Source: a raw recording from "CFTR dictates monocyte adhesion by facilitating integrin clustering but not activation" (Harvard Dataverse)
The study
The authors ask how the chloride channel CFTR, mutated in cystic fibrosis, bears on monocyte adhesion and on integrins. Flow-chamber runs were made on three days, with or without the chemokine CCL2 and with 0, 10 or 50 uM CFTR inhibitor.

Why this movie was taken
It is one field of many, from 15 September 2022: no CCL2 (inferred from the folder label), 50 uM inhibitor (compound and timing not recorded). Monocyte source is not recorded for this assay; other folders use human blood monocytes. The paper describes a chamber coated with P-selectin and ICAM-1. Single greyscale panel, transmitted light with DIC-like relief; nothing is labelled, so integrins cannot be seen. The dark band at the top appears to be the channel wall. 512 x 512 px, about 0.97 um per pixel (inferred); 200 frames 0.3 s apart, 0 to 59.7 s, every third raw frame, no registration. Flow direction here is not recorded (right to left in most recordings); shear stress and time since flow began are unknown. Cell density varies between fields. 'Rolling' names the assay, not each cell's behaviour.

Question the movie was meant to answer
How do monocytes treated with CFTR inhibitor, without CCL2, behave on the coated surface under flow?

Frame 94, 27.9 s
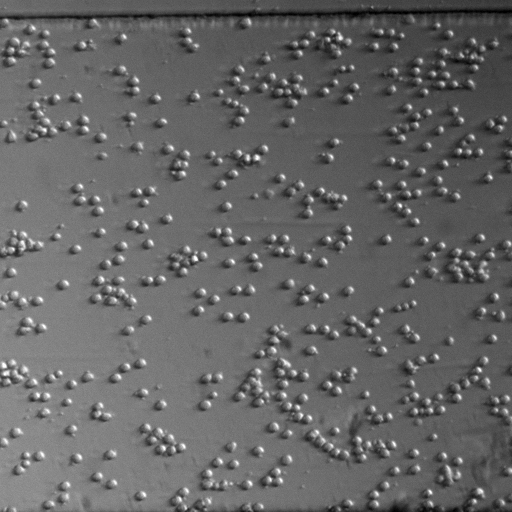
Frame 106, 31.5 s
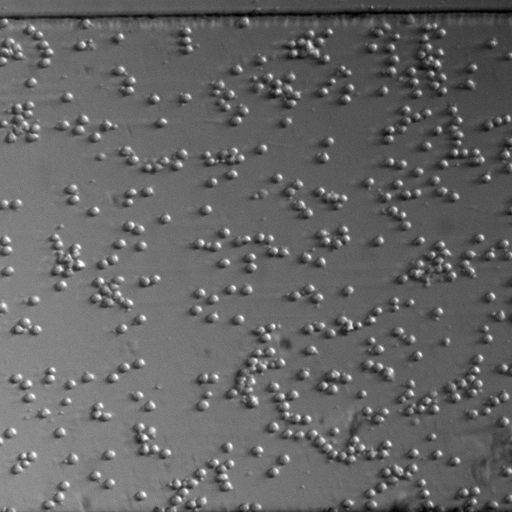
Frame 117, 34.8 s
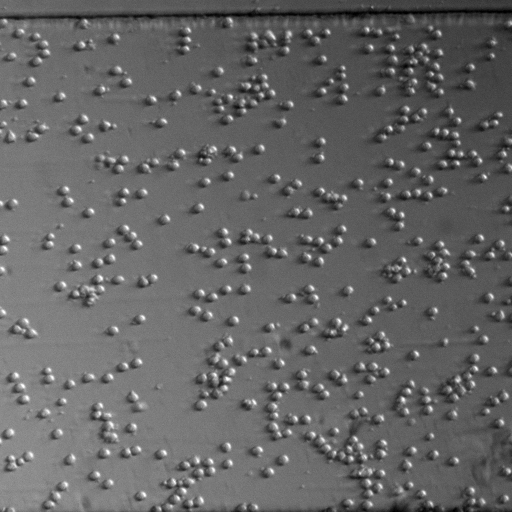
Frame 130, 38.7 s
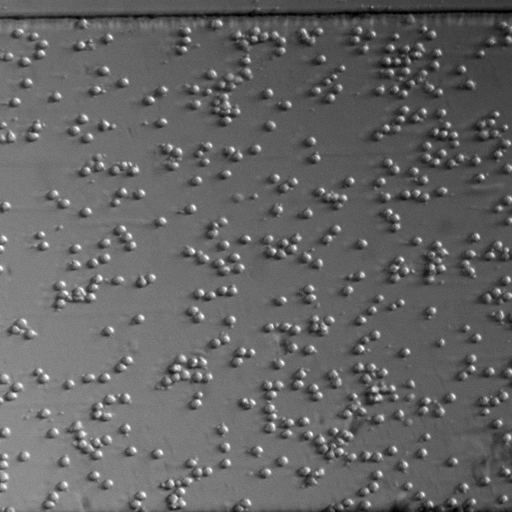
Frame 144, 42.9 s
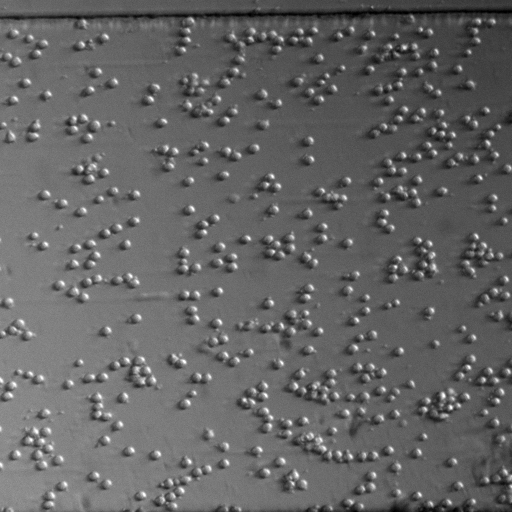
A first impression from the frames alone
Arrival of one clump is followed by release of the group it touched, like a relay. Seen: a clump crosses a resting column by 25.8 s, and the column's upper cells let go at 29.7 s and pack against that clump. A later clump brakes against a pack after 49.8 s, and the pack's downstream arm bunches and detaches by 51.9 s. A joined pack also unreels after more cells pile in at 56.4 s. Inference: an arriving clump brakes but also loads or loosens the cells it meets, passing release downstream. This would make detachment spatially correlated, not cell-autonomous. Chance is the main alternative, because releases are frequent everywhere in this dense field.

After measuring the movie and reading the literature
Touching monocytes sometimes leave together; no clear relay
In a flow chamber, about one in six detected departures of a resting monocyte coincided with that of a touching neighbour, far more than chance, but a single new cell landing against a resting cell did not clearly make it leave, and evidence that an arriving clump does so is weak.

The relay as proposed is not established: single arrivals show no clear effect, clumps are positive in three of six movies, and the decisive test (raw rate, matched shear, whole-group departures) could not be run.

Monocytes resting in packs are hit by cells and clumps from upstream. The first reader saw packs let go seconds later and proposed that release is passed on. Two of the three sequences look as described: a clump crosses a column at frames 84-87 and its upper cells leave at 99-100; a loaded pack loses an arm at 173-174. The third pack loosens before the pile-in. Local rates rise in the first two, on at most eight events after contact. Such sequences are cheap: about half of untouched groups in this movie lose a cell in an equal window.

I tracked cells in six movies, with and without inhibitor and one with CCL2, counting a release only when the site emptied, and compared each resident with its expectation for movie, time, residence age, crowding and position. After a single cell arrived from upstream, release at 1.2-3.9 s was 1.07 [0.91,1.24] of expectation (1.11 [0.99,1.24] inclusive). An injected doubling was recovered as 1.95, so a large effect is excluded and a small one is not. Downstream arrivals gave a weak 1.20 [1.07,1.35], unexplained.

Upstream clumps gave 1.44 [0.93,2.00] strictly and 1.52 [1.13,1.93] inclusively, carried mainly by this movie and one uninhibited movie, with three movies below 1. With many windows tested this is a hint.

What is firm is narrower than "cells leave in groups". Of 2,850 releases, 476 (17%) coincided with that of a touching cell, against 69 expected by shuffling, above every shuffle in six of six movies, and unchanged when sites had to stay empty. The other 83% had no detected simultaneous partner. At 22-36 px the 0.3-0.9 s excess is absent, and it is similar with and without inhibitor, so it is no sign of a CFTR effect. Images show knots moving off as one body.

The plain reading is that touching cells stick, push or shelter one another and partly leave together. That is inferred: bonds and flow were not measured, and sampling at 0.3 s cannot separate joint departure from a faster sequence. A longer excess downstream of a departed cell would fit lost shelter or collision, but shared fragility remains.

The record does not mention this and the source paper could not be opened. The nearest paper opened shows that an approaching cell alters shear above an adherent one, without release counts.

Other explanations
1. Clump relay (an arriving clump loads or loosens the group), about 20%. For: main 1.93 [1.13,2.95], n=19, and other5 2.35 [1.11,3.83], n=16; pooled inclusive interval above 1; any-clump same-frame 1.71 [1.17,2.28] inclusive, possibly direct knocking or occlusion; E1 and E2 rates rise. Against: strict pooled interval includes 1; estimate below 1 in 3 of 6; many windows, no correction. Any-clump contact gives 0.93 without and 4.77 with a neighbour release in the preceding 0.9 s; but that conditions on a possible step of the relay, and upstream clumps without it still read 1.19 [0.71,1.74] strict, 1.30 [0.91,1.71] inclusive.
2. Independent cells and chance: rejected for release in general, yet sufficient for any single named sequence; 83% of releases were unpaired.
3. Lost shelter, or knocking by the released upstream cell: possible contributor, about 35%. After an upstream neighbour leaves the excess lasts (1.24, 1.44, 1.46 at 1.2-2.1, 2.4-3.9, 4.2-6.0 s; the first interval includes 1); after a downstream one it does not (1.13, 0.93, 1.02). A shared-fragility gradient could also do this.
4. Weak effect of downstream arrivals: 1.20 [1.07,1.35] at 1.2-3.9 s, and any arrival 1.28 [1.08,1.48] at 4.2-6.0 s. Not what an upstream push predicts; unexplained, perhaps residual group activity.
5. Braking: upstream clump contact 0.37 [0,0.82] at 0.3-0.9 s strict (n=4), but 0.87 inclusive, so possibly definitional.

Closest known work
Nearest opened: PMC3281875 (selected passages), tumour cells approaching, colliding with, forming transient aggregates with and detaching from an adherent neutrophil. Same: an arriving cell changes local shear above the adherent cell. Differs: pairs, flow measured, no release rates, no packs. Left as new: only the counts of co-release at contact distance, and the null for single arrivals.
PMC13685610 (opened): related study of monocyte adhesion that cites the source paper; no correlated release in the passages seen.
PMC4928115 (abstract only): neutrophil microjumps on P-selectin when a tether breaks; within one cell.
PMC6857480 (abstract only): review of detachment under shear; not checked for neighbour effects.

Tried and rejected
Time-shifted arrivals as null first gave an apparent 1.3-1.4x excess after contact, and 15x at lag 0. Lag 0 is mostly a released cell found again a few pixels downstream and counted as an arrival. The later excess fell with 9 px separation, an emptied site and matching. A clump effect of 1.36 [1.12,1.65] partly counted the clump's own cells as residents; requiring residence before contact gave 1.22 [0.91,1.54] strict, 1.24 [1.00,1.48] inclusive. Intervals in checks used 8-14 bootstrap samples and are superseded by checks. Passing cells: same-frame 2.8-3.4x, confounded with the released cell itself.
Could processing produce the finding? No projection or averaging. Keeping every third frame merges releases up to 0.3 s apart, so 'same frame' may hide a fast sequence: simultaneous departure and a relay faster than 0.3 s cannot be told apart. A passing clump hiding several cells is unlikely to explain co-release, since 448 of 2,653 persist when sites stay empty. Undercounting in dense packs (E2 arm missed) may hide co-release and clump effects. Fields are not independent donors.

